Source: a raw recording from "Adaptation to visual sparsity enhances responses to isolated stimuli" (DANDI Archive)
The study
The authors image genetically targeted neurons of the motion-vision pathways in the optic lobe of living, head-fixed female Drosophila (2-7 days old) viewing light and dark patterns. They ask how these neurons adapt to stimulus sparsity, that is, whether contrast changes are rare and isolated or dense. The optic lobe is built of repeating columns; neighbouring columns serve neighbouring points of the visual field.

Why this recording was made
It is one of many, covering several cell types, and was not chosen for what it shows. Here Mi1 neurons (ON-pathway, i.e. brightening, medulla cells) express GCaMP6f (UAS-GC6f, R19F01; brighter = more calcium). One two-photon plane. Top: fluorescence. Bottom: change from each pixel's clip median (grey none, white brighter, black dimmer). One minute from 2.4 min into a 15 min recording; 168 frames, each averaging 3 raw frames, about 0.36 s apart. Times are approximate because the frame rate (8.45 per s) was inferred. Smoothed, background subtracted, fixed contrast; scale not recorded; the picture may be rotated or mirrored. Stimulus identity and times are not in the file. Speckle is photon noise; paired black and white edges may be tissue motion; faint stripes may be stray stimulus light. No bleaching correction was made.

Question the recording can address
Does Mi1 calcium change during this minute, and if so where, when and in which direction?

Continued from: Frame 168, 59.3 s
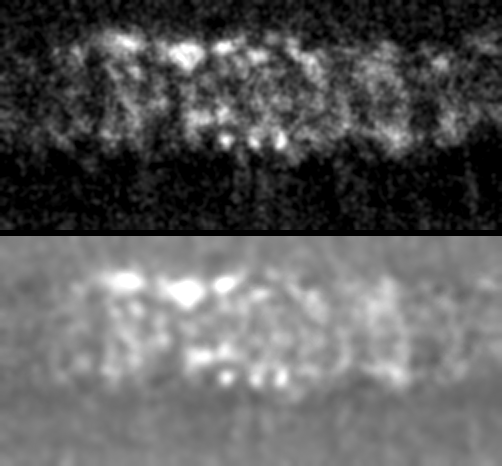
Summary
Mi1 neurons carry local brightening signals down medulla columns. From other work, light reduces glutamate release from L1; GluClα and the GABA receptor Rdl then both contribute to Mi1's ON response (PMC6845231), and Mi1 excites T4. Here GCaMP6f shows Mi1 calcium rising and falling around a resting level, usually in both arbor layers together, so signals probably fill whole cells. From 0 to about 20 s, separate columns mostly took turns: surges at 0.7, 2.1 and 14.9 s lost much of their excess within about a second, while the central column was often below median, as at 11.4 and 16.7 s. The far flank stayed raised until about 17 s. From about 27 to 44 s the central column was high in nearly every frame, in repeated pulses that peaked at 40.8 s, while most columns beyond its immediate neighbour sank about 20–50% below median. Many columns rose together at 3.2, 21.3, 25.6, 45.8, 51.8, 54.3, 56.8–57.2 and 59.3 s. Arbors changed sharpness with only some of these swings, so focus exaggerates a few of them. Columns also acted separately late on, as at 49.0 s. Successive local brightening and darkening would explain much of this, but the stimulus is unknown. Which arbor layer faces the medulla's outer surface is also unresolved.

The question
The movie answers it partly. Mi1 calcium does change, in both directions and in particular columns. The best evidence for rises is one-column or small-group surges in both layers while other columns stay unchanged or fall: 2.1, 14.9, 15.3–16.7, 33.4 and 40.8 s, and the second site at 48.3–49.0 s. The best evidence for decreases is the central loss at 7.5 and 11.4 s and the central deficits at 47.6–48.6, 56.1 and 57.9 s, when arbors were not blurred. Focus or stray light makes the size of changes uncertain at 21.7, 44.4–45.1, 55.0–55.7, 56.4 and 58.6 s. The tissue also shifted slightly from about 25 to 43 s, but the central excess remains after realignment. Without stimulus times, the frames cannot show what drove any change, or test adaptation to sparsity.

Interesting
1. Mi1 calcium falls below median for seconds (7.1–9.2 s), sometimes beside a surging column (9.9 s). Resting activity may let Mi1 report darkening too, since activating L1 lowers Mi1 calcium in other work (PMC6079023), or surrounds may inhibit it. I am fairly sure of the deficits, unsure of the cause. Local dark spots versus surround flashes, with a glutamate sensor on Mi1 dendrites, would help separate these. Knocking down GluClα in Mi1 alone would not be decisive, because its ON responses survive that (PMC6845231).

2. Response duration differs between columns: about a second at 2.1 s, but some 17 s of repeated pulses at the centre, with brief lapses such as 42.6 s. This could reflect different stimulation or different adaptation. Confidence is moderate for the difference, low for adaptation. Giving each mapped receptive field identical flashes would test it.

3. Arbor layers do not always match: in the group beside the centre, the outer arbor rose more at 15.3–16.7 s, whereas the inner rose more around 33–36 s. Calcium handling or synaptic input may differ between input and output arbors. Confidence is low, because tilt or focus could mimic this. Fast volumetric imaging with a calcium-insensitive red marker, repeated with a voltage indicator, would test it.

